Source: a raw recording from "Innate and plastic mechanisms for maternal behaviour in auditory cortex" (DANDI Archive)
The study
Mouse pups away from the nest emit ultrasonic distress calls. The authors imaged calcium in excitatory or inhibitory auditory cortex neurons of female mice while playing tones, pup calls and calls morphed to be faster or slower. They ask how much cortical sensitivity to calls is innate, and how experience with pups and oxytocin shape it.

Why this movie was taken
It is one of many recordings made to compare responses before and after co-housing with a mother and litter. Here the virgin female is still pup-naive; she was later co-housed during playback of slowed calls. Two-photon imaging in vivo, one grey panel: excitatory neurons carry a calcium indicator (not named in the file) and a cell brightens as calcium rises with firing. Calls with changed intervals between syllables were played, but sound times are not stored, so no change can be tied to a particular call. The clip runs 0 to 59.14 s (232 frames, about 0.26 s apart), from raw frames 490-723 of 820. It is a running mean of 3 frames (0.8 s), lightly smoothed, with fixed contrast and no motion or bleaching correction. Scale is not recorded; the view may be rotated or mirrored. The excerpt was not chosen for its content and may be uneventful.

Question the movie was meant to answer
Do excitatory cells change in brightness during this period of call playback and, if so, which cells, when and for how long?

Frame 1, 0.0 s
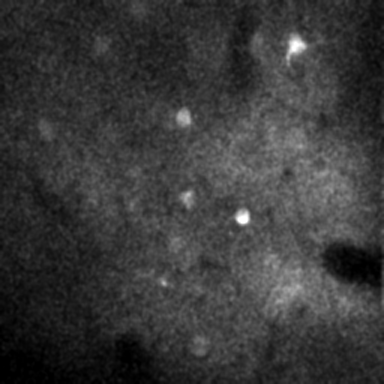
Excitatory neurons of the auditory cortex carry sound information arriving from the thalamus and from neighbouring cortical cells. When one fires, voltage-gated channels let calcium into its soma, the indicator binds it, and the cell brightens for far longer than the spikes last. Here those neurons belong to a pup-naive virgin hearing calls with altered syllable timing, so the recording samples the sensitivity present before experience with pups, when inhibition and oxytocin have not yet been engaged by maternal learning.

At this moment only a handful of somata stand out from a diffuse haze, probably neuropil: dendrites and axons whose indicator blurs together. The brightest are a compact round cell and an angular cell whose proximal process, probably a dendrite, is also filled. Two moderately bright cells lie nearby, and several faint ones barely exceed the haze, as expected if most labelled neurons are near resting calcium. The unlabelled dark gaps are probably blood vessels or their shadows.

One frame cannot separate firing from high resting calcium or heavy indicator expression. The round cell's evenly filled soma, with no darker nucleus, could even mean an overfilled, unhealthy cell. Only rises and decays over the coming seconds will reveal activity.

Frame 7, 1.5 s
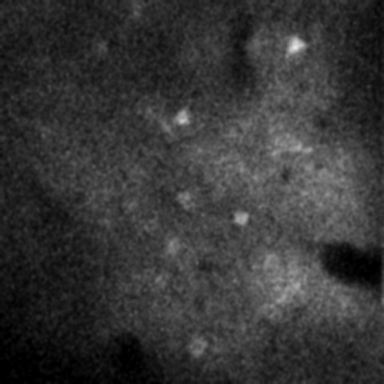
Several excitatory neurons are probably clearing calcium after firing that ended near the start of the clip. The round cell stays bright for about half a second, then loses half its signal by 1.3 s and is a modest grey by 1.5 s. The moderate cell beside it dims on almost the same schedule. The angular neuron begins about half a second later and loses much of the signal in its proximal process, as expected because a thin dendrite has little volume and clears calcium faster than a soma. The upper moderate cell eases only slightly, and a small bright spot among the lower cells, perhaps a piece of dendrite or axon, goes dark by 1.0 s.

The large gap, the small hole and the faint somata hold their places while this happens, and the tissue shifts sideways by only about a tenth of a soma's width. That makes loss of calcium a better explanation than a change of imaging depth, although a single plane cannot exclude a small axial shift. Thin strands that appear beside the upper moderate cell and within the brighter neuropil by 1.5 s could be such a shift or brief calcium in fine processes.

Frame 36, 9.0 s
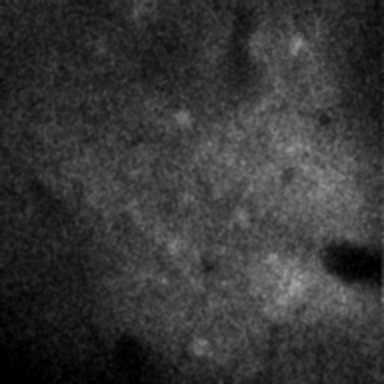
The neurons that were bright at the start settle back toward resting calcium, and no soma begins a lasting new rise in these 7.5 s. The round cell falls with a time constant of about 1.5 s and is near its floor by about 5 s; the upper moderate cell dims quickly until about 3 s and then more slowly. Decay at this pace fits pumps removing calcium while the indicator releases it: half-decay times of 1.8 ± 1.1 s were measured for one common virally delivered indicator in mouse motor cortex [PMC4177405], though the indicator here is not named.

The angular neuron fades more slowly and unevenly, with small rebounds near 3.2 and 6.2 s, which suggests that a little firing continues. The faint soma against the upper moderate cell brightens for about one second around 3.8 s, perhaps a few spikes.

The dark gaps, the neuropil and the faint somata keep their pattern throughout, so bleaching and loss of the imaged layer are both unlikely. This is a quiet spell: by about 4 s, none of the strongly changing somata remains far above its own baseline except the weakening angular one.

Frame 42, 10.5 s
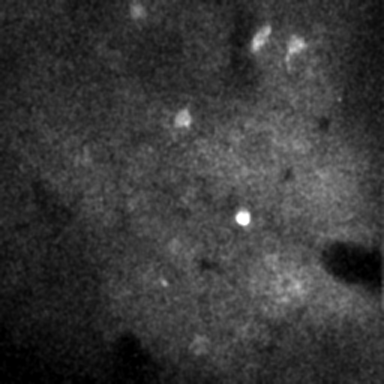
A group of excitatory neurons begins firing within about one second, ending the quiet spell. The round cell starts first, at about 9.3 s, and reaches the display ceiling by 10.5 s. The elongated cell beside the dark upper gap rises from 9.7 s, and from about 10.2 s the angular neuron, the upper moderate cell and a soma at the upper border of the field follow. Climbs lasting half a second to a second suit calcium accumulating over repeated spikes.

The angular neuron's proximal process brightens together with its soma. Spikes that spread back into the dendrite could load it with calcium, as somatic bursts do in other cortical pyramidal cells [PMC6974354]. The small spot among the lower cells flashes again at 9.7 s and is already fading, probably a separate piece of dendrite or axon.

All these cells light up where they lay dim before, while the large gap, small hole and faint somata stay unchanged. Common input, or a change in the animal's state, could recruit several neurons this closely. The sounds' times are unknown, so a call cannot be named as the trigger.

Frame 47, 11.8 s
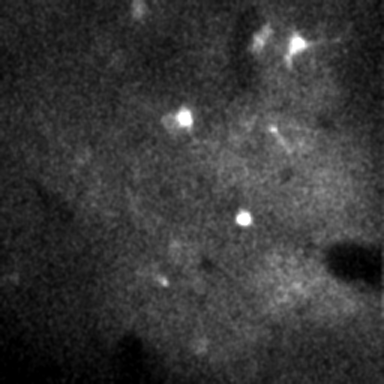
The coordinated firing reaches its peak. The upper moderate cell jumps from dim to the display ceiling in under a second, by 11.0 s, and stays there, while the elongated cell and the soma at the upper border peak in the same instant and then decline. Different cells therefore share an onset but not a duration: the two that fade probably fired briefly, and the upper moderate cell probably kept firing.

The angular neuron gains until 11.8 s, and a second thin process on its far side becomes visible from 10.8 s as calcium fills the soma and its dendrites. A faint soma touching the upper moderate cell lights up by 11.5 s; it has its own time course, so it is probably a separate neuron and not spill-over. A strand within the neuropil brightens from 11.3 s and the small spot among the lower cells flashes a second time, as expected of local calcium in active dendrites or axons.

The tissue shifts sideways by about a tenth of a soma's width near 11.8 s. That could blur fine processes but not create these somatic rises. The round cell's signal is clipped at the ceiling, so changes in its firing are hidden.

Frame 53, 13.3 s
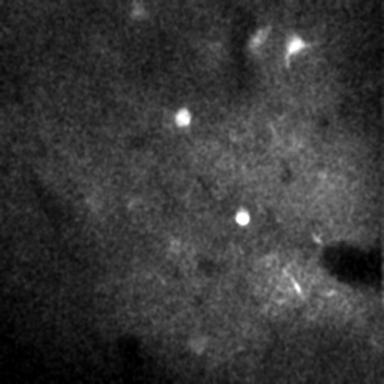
The recruited neurons move from shared onset to separate endings. The elongated cell and the soma at the upper border continue to lose calcium, and the faint soma against the upper moderate cell is nearly gone by 12.8 s, so its firing lasted about a second. The upper moderate cell remains at the display ceiling and eases only slightly by 13.3 s; the round cell stays clipped. Both probably keep firing, since their calcium is not yet falling freely. The angular neuron dips slightly and keeps its near process.

The strand in the neuropil fades within about one second of its peak. A different thin process in the lower neuropil then lights up from about 12.8 s, followed closely by a small spot at the edge of the large dark gap. Their near-simultaneous rise suggests calcium entering branches of one dendrite or axon, whose cell body need not be in view. The tissue was displaced slightly until 12.5 s, but these segments brighten after it had returned, which makes a local calcium rise the better reading.

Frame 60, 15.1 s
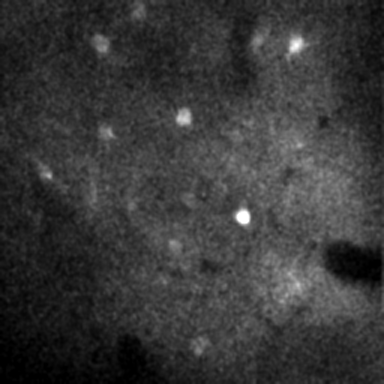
New excitatory neurons join while some of the earlier ones wind down, so activity passes across the imaged population. On the side of the upper moderate cell away from the round cell, the corner soma rises from about 13.8 s and is clear by 14.3 s. A second soma and a small bright one beside the dark oblique streak follow together from about 14.6 s. The three rise within one second from barely visible patches, as expected of calcium entering during spikes; the closely matched pair may share input.

The upper moderate cell finally falls and loses a third of its signal between 13.3 and 15.1 s, so its firing has slowed or stopped. The angular neuron declines gently and its near process more strongly. The dendrite-like strand and the spot at the large gap's edge peak together at 13.8 s and vanish together by about 14.8 s, which strengthens the idea that they belong to one cell.

The round cell dips at 14.3 to 14.6 s and regains the ceiling by 15.1 s. A short pause in firing followed by new spikes fits best, because the tissue hardly moves at that time.

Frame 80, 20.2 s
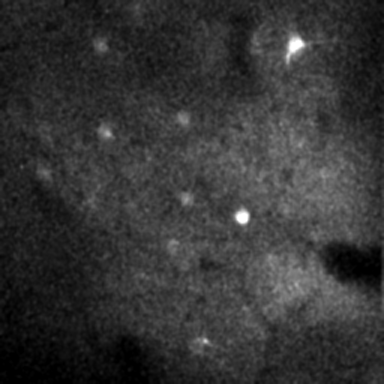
A large part of the visible population is active at once. The round and angular cells, the corner soma, the second soma and the soma beside the oblique streak are all elevated near 16.5 to 17 s. The angular neuron regains its near process from about 15.5 s and brightens in both soma and processes, probably through renewed firing that also loads its dendrites.

The round cell begins to dip at about 17.2 s, before the tissue jolts sideways by about a sixth of a soma's width at 17.7 to 18.2 s, and it recovers more than a second after the tissue has returned. A pause in firing probably explains most of that dip. The angular neuron's dip and its blurred process at about 18.2 s coincide with the jolt, so motion may account for those. The moderate cell beside the round one brightens just then and stays up for the remaining two seconds, too long for the jolt to explain.

The upper moderate cell fades with a time constant of about 3.5 s, slow enough that its firing probably tapered. The corner soma declines even more gradually. A bright point flashes at the edge of the lowest soma at 20.0 s; a local calcium event in a process crossing it is possible.

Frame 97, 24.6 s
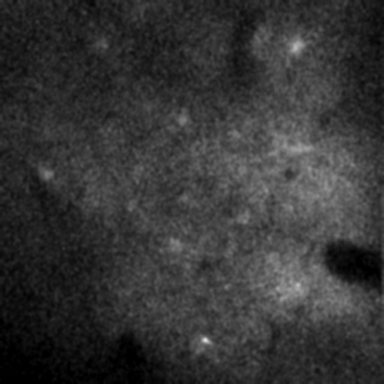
The period of widespread activity ends and the neurons clear their calcium at different rates. The round cell leaves the display ceiling at about 20.7 s, loses half its signal by 22.3 s and is near its floor by 24.6 s; its smooth fall, with a time constant just under 2 s, suits firing that simply stops. The angular neuron falls much more slowly, losing its processes by about 22.8 s but keeping a dim soma, which suggests tapering spikes. The moderate cell beside the round one holds steady until 22 s and then drops within about 1.5 s, so the endings are not simultaneous.

The elongated cell makes a small rise at 21.2 to 23.5 s, and the soma beside the oblique streak brightens again from 23.8 s. A horizontal strand emerges in the neuropil by 24.6 s, and the bright point at the lowest soma, gone by 20.7 s, returns there. These are brief, local changes of the kind active fine processes would make.

The large gap, hole and faint somata keep their appearance throughout, which argues against the bright cells merely leaving the imaged layer.

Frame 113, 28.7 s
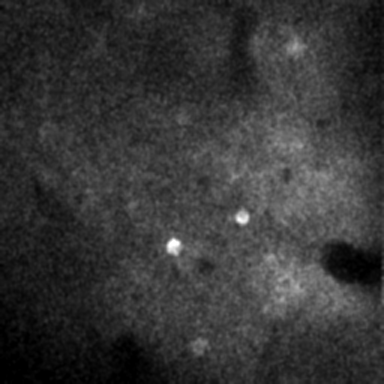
Two excitatory neurons fire bursts one after the other, breaking a second quiet spell. The soma beside the small dark hole in the central neuropil is a faint disc until 27.1 s, begins to rise at 27.4 s and is at the display ceiling by 27.9 s. The round cell, silent for several seconds, rises from about 28.2 s and is bright by 28.7 s. Both light up within outlines that were already there, while the hole, the large gap, the upper soma and the lowest soma's ring hold their shapes. Fast, cell-confined rises are what calcium entering during spikes produces, and the flat neuropil shows that general excitation does not rise with them. The first cell has eased only a little by 28.7 s.

Earlier in the interval, the soma beside the oblique streak fades from about 25.9 s. The horizontal strand peaks near 25.1 s and is gone by 26.6 s, and the bright point on the lowest soma flashes again near 26.4 s. Repeated flashes at one place suggest a particular dendrite or axon crossing there. Whether a call triggered any of these cells cannot be known.

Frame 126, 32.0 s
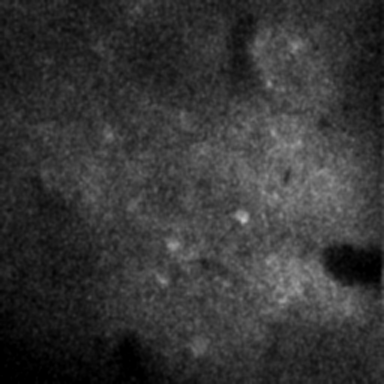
The two excitatory neurons now clear calcium after their bursts. The cell beside the small dark hole loses half its signal by 29.4 s and declines more slowly to a dim soma by 31.0 s, with a time constant of about 1.3 s. The round cell peaks at 28.9 s and has fallen halfway by 30.0 s. Both keep their outlines while the large gap, upper soma and lowest soma stay unchanged, so the decay test set earlier is met. A fast-then-slow fall suits pumps removing calcium as the indicator releases it, and the staggered peaks suggest separate bursts.

The round cell brightens again to a lower peak at 31.5 s, a weaker second burst, while the other keeps fading. The small spot below it flashes at 31.0 s at the same place as in the opening second and around 10 s, and the oblique strand seen in the neuropil near 12 s returns at about 31.2 s. Structures that reappear unchanged at the same spots are probably particular dendrites or axons that fill with calcium when active. The soma on the far side that was active around 17 s is just beginning to brighten at 32.0 s.

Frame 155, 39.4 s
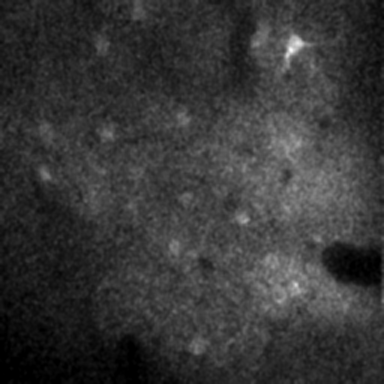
Several excitatory neurons fire in a shared double episode. The far-side soma active around 17 s rises from 32.0 s, and the corner soma and the one beside the oblique streak follow at about 33.3 s. The round cell peaks at 34.0 to 34.3 s, falls to a trough near 35.1 s and peaks again at 35.8 s; the far-side and corner somata show the same two peaks and dip. The streak soma dips too, but peaks only at about 36.9 s. The tissue stays almost still during these seconds, so common input is a better explanation than motion. The cell beside the small hole stays dim and the neuropil changes little, which shows that only a subset is driven.

The oblique strand in the neuropil flashes at 37.1 s. At 38.7 to 38.9 s the process in the lower neuropil and the spot at the large gap's edge flash together, exactly as they did at 13.8 s, which makes it likely that both belong to one dendrite or axon.

The angular neuron, dim until about 38.7 s, then brightens by 39.4 s with two processes, probably firing that also fills its dendrites. Its decay will show how brief the burst is.

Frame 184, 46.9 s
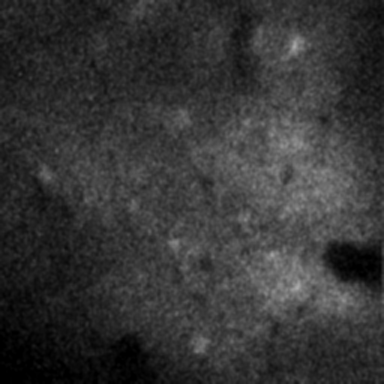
Separate excitatory neurons fire short bursts in turn. The round cell is dim at 39.9 s, reaches the display ceiling by 40.7 s and loses half its signal by about 42.2 s, with a time constant near 1 s. A short strand with a bright bead lights up beside it at 40.4 to 41.5 s and fades with it, so it could be one of its own processes, although the junction is not clear. The far-side soma makes a smaller peak at the same time, and the oblique strand in the neuropil flashes again at the place where it flashed at 37.1 s.

The angular neuron fires twice: it peaks at 39.9 s, dips by 42.2 s, peaks again at 43.5 s with its near process refilled, then fades over about three seconds to a small patch. Process and soma rise and fall together both times, as expected if spikes load the dendrite.

Near 45.2 s the soma beside the oblique streak brightens for about a second and the round cell makes a weak rise with it. These probably reflect a few spikes each. The small hole, large gap and resting somata change little, and by 46.9 s the field is quiet again.

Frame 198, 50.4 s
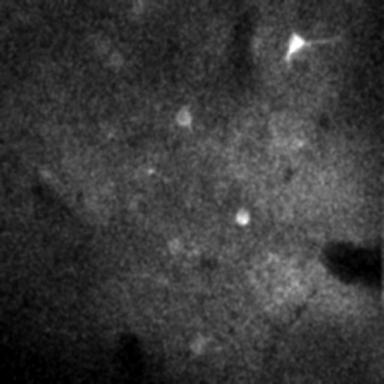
The angular neuron fires strongly, and two other excitatory neurons join it about two seconds later. It is a modest patch until 48.1 s, brightens steadily through 48.6 s as two processes appear, and is at or near the display ceiling from about 49.4 s onward. A signal held at the ceiling for this long points to repeated spikes, which would also explain the filled dendrites. The upper moderate soma, large gap and small hole change little while this happens. The tissue jolted slightly at 47.1 to 47.4 s, but it had returned before the rise began.

From 50.2 s the upper moderate soma brightens as a ring around a darker centre, as expected when calcium rises in cytoplasm around an indicator-poor nucleus, and shows a short process. The round cell lights up in the same half second. A faint soma beside the corner cell and a small spot between the oblique streak and the upper moderate cell appear too. A second small jolt at about 49.7 to 49.9 s precedes these rises by a fraction of a second. It cannot create bright somata, though a movement or change of state could accompany shared input. Whether their decay is also shared is still to be seen.

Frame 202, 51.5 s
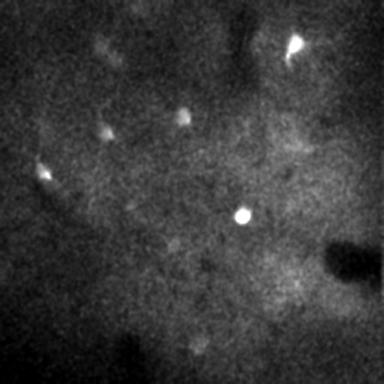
A second coordinated episode spreads through the imaged neurons. The round cell climbs from dim to the display ceiling between 50.2 and 50.7 s and stays there; clipping hides whether its firing continues. The upper moderate soma peaks at about 51.2 s. From 50.9 s two somata on the side away from the large gap, the same pair that rose together near 15 s, brighten side by side and are strong by 51.5 s, the far-edge one most. The angular neuron remains at the ceiling. At least five neurons are therefore active within about one second, which suggests shared input, while the lowest soma, large gap and neuropil show no matching rise.

The upper soma remains a ring at 50.9 s and looks filled by 51.2 s before its short process weakens. Calcium does enter nuclei after somatic rises in other neurons [PMC1950097], so a little nuclear indicator could cause this, but a slight shift of the soma is as likely. The small spot nearby fades after 51.2 s, and the angular neuron's long process weakens while its soma stays bright. A thin dendrite may clear calcium sooner than the soma.

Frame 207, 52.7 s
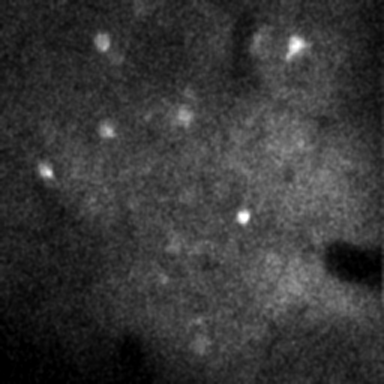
The episode continues, with cells entering and leaving it at different times. The round cell stays at or near the display ceiling and has eased only slightly by 52.7 s, so its firing has probably not fully stopped. The upper moderate soma is already clearing calcium, a steady fall that began at about 51.2 s. The pair on the far side holds a high plateau, which suggests continued firing.

In the corner opposite the large gap, the brighter of two faint patches becomes a distinct soma between about 52.0 and 52.7 s. It probably starts to fire here; its partner, which had brightened about two seconds earlier, does not rise with it. The elongated cell beside the dark upper gap begins to brighten again from 52.5 s. These later recruits show that the neurons do not simply fire as one block.

The tissue is displaced sideways by about a sixth of a soma's width at 51.7 to 52.5 s, the time when the upper soma looks blurred and thin processes of the far-side pair and the angular neuron change. Motion may explain those details, but not the corner cell's climb, which persists after the tissue has returned.

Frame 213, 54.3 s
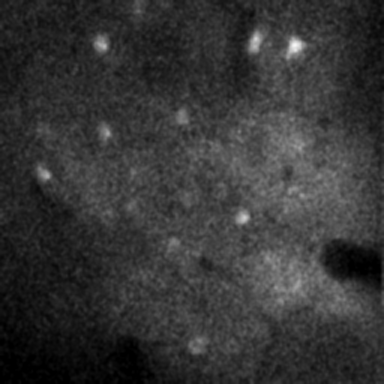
The round cell begins clearing calcium after its burst, and the elongated cell fires one. The round soma stays near its ceiling until about 53.2 s, then drops to a moderate grey by 54.3 s, keeping its round outline while the large gap and neuropil hold steady. That supports the end of firing and not a cell sliding out of the plane; the fall resembles the decline after its 40.7 s burst.

The elongated cell beside the dark upper gap climbs from a faint crescent at 52.7 s to a peak at 53.5 s and has begun to fall by 54.3 s. A rise of under a second followed by decay suits a short burst. The angular neuron, bright for four seconds, is fading as well, and its processes shorten with its soma.

The pair on the far side starts to decline together at about 53.5 s, as expected of cells that share their drive, while the corner soma holds a steady intermediate level and so is probably still firing. The upper soma's curved process is gone by about 53.8 s, and a U-shaped strand shows briefly in the lower neuropil around 54.0 s; both are too short-lived to assign to a cell.

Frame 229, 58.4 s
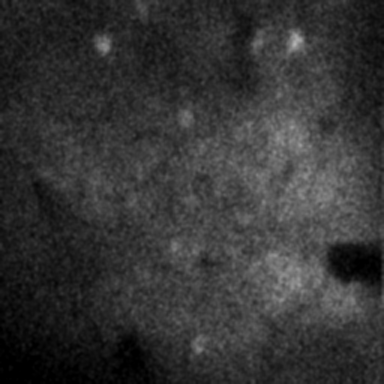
The neuron in the corner opposite the large gap fires its strongest burst while the rest of the group winds down. Its signal steps up from an intermediate level at about 54.8 s, peaks near 55.8 s at about twice that level, and then falls to a moderate grey by 58.1 to 58.4 s. The earlier level followed by a second climb suggests that firing continued and then intensified. The fall is steady from 56.3 s, in a tissue that stays still until a small sideways shift at 58.4 s, so calcium clearance explains it well.

The round cell keeps fading and nearly merges with the neuropil by 58 s, with a tiny rise near 55.8 s. The elongated cell declines over about three seconds. The two far-side somata fall together by 55.0 s and are near their floor by 57.1 s; ending as well as starting together strengthens the case for shared input. The angular neuron holds a low, even level until 57.3 s, with its near process faintly refilled around 57 s, then drops a little. The upper moderate soma makes only a slight bump near 56.7 s. The active group is thus dispersing one cell at a time.

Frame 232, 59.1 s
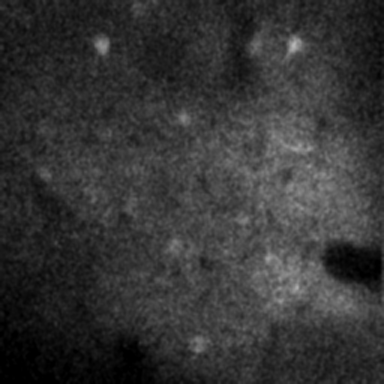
No excitatory neuron begins a clear new burst in these last 0.7 s. The round, elongated and far-side cells are near their resting level, the angular neuron stays modestly bright, and the corner soma, which had been falling, levels off and rises slightly by 59.1 s. A few further spikes could hold its calcium up, but the change is small and follows a brief sideways shift of the tissue at 58.4 s, so it is not secure.

A thin curved process, probably a dendrite, appears in the brighter neuropil from 58.6 s and is sharpest at 58.9 s, where a strand also showed near 25 s. Local calcium in an active branch would do this; because the tissue has just moved, a slight change of focus could too. A short process on the angular neuron also shows again.

Across the clip, the best-supported activity is sparse bursts lasting seconds in a few cells, some of them in shared episodes, and none can be tied to a call.

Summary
Excitatory neurons of auditory cortex admit calcium when they spike, and pumps then clear it, so indicator brightness follows firing with a lag. In this pup-naive female, about a dozen somata change strongly while the neuropil and many faint somata stay flat, which indicates sparse firing.

The changes are mostly activity and not motion. Vessels, holes and resting somata keep the same pattern when the active cells are bright and when they are dim, and the tissue shifts sideways by at most about a sixth of a soma's width, briefly. Rises take under a second or so and most decays have time constants of about 1 to 3 s. Small axial shifts cannot be excluded for single flashes of thin processes.

Activity comes in episodes. After a decay at the start, the field is quiet from about 4 to 9 s. Five somata then rise between 9.3 and 11 s, others join from 14 to 18 s, and all decline by about 24 s. Separate bursts and a smaller shared episode follow from 27 to 46 s. A second large episode runs from about 48 to 57 s.

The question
Yes, excitatory cells change in brightness. The round cell is bright at 0-1 s, from about 9.5 to 22 s with dips, and in peaks at 28.9, 31.5, 34.0, 35.8, 41.0 and 50.7-53.2 s. The angular neuron is bright at the start, from 10.5 to about 23.5 s, at 39.9 and 43.5 s, and from 48.4 to about 54.5 s. The upper moderate cell peaks at 11-13 s and 51 s. The elongated cell peaks at 11.0 and 53.5 s. The cell beside the small hole fires once, at 27.9 s, and has decayed by 31 s. The corner cell is raised from 14 to 20 s, around 34 s, and most strongly at 55.8 s. The two far-side cells are raised from about 15 s, between 32 and 38 s, and from 51 to 54.5 s.

Clipping at the display ceiling hides true peaks of the brightest cells. Without sound times, nothing here shows that calls drove any change.

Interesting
1. Groups of neurons start together: five somata between 9.3 and 11 s, and at least five between 50.2 and 51.5 s. The round and upper moderate cells co-vary (r = 0.65, above every time-shifted comparison). Calls, spontaneous network events or a change in arousal could recruit them. Confidence in the co-activation is high, in any cause low. Aligning the traces to sound times, with running and pupil size recorded and a silent control, would separate these.

2. Two far-side somata rise together near 15, 32-34 and 51 s and fall together by 55 s (r = 0.77). They probably share input. Confidence is moderate, because the episodes are few; the full recording would test it.

3. The process in the lower neuropil and the spot at the edge of the large gap flash together at 13.8 and again at about 38.8 s, each for about one to two seconds. They may be two parts of one dendrite or axon whose soma is out of view. Confidence is moderate. Volumetric imaging with a structural marker would trace them and would also settle whether the angular neuron's processes brighten because spikes spread back into its dendrites.

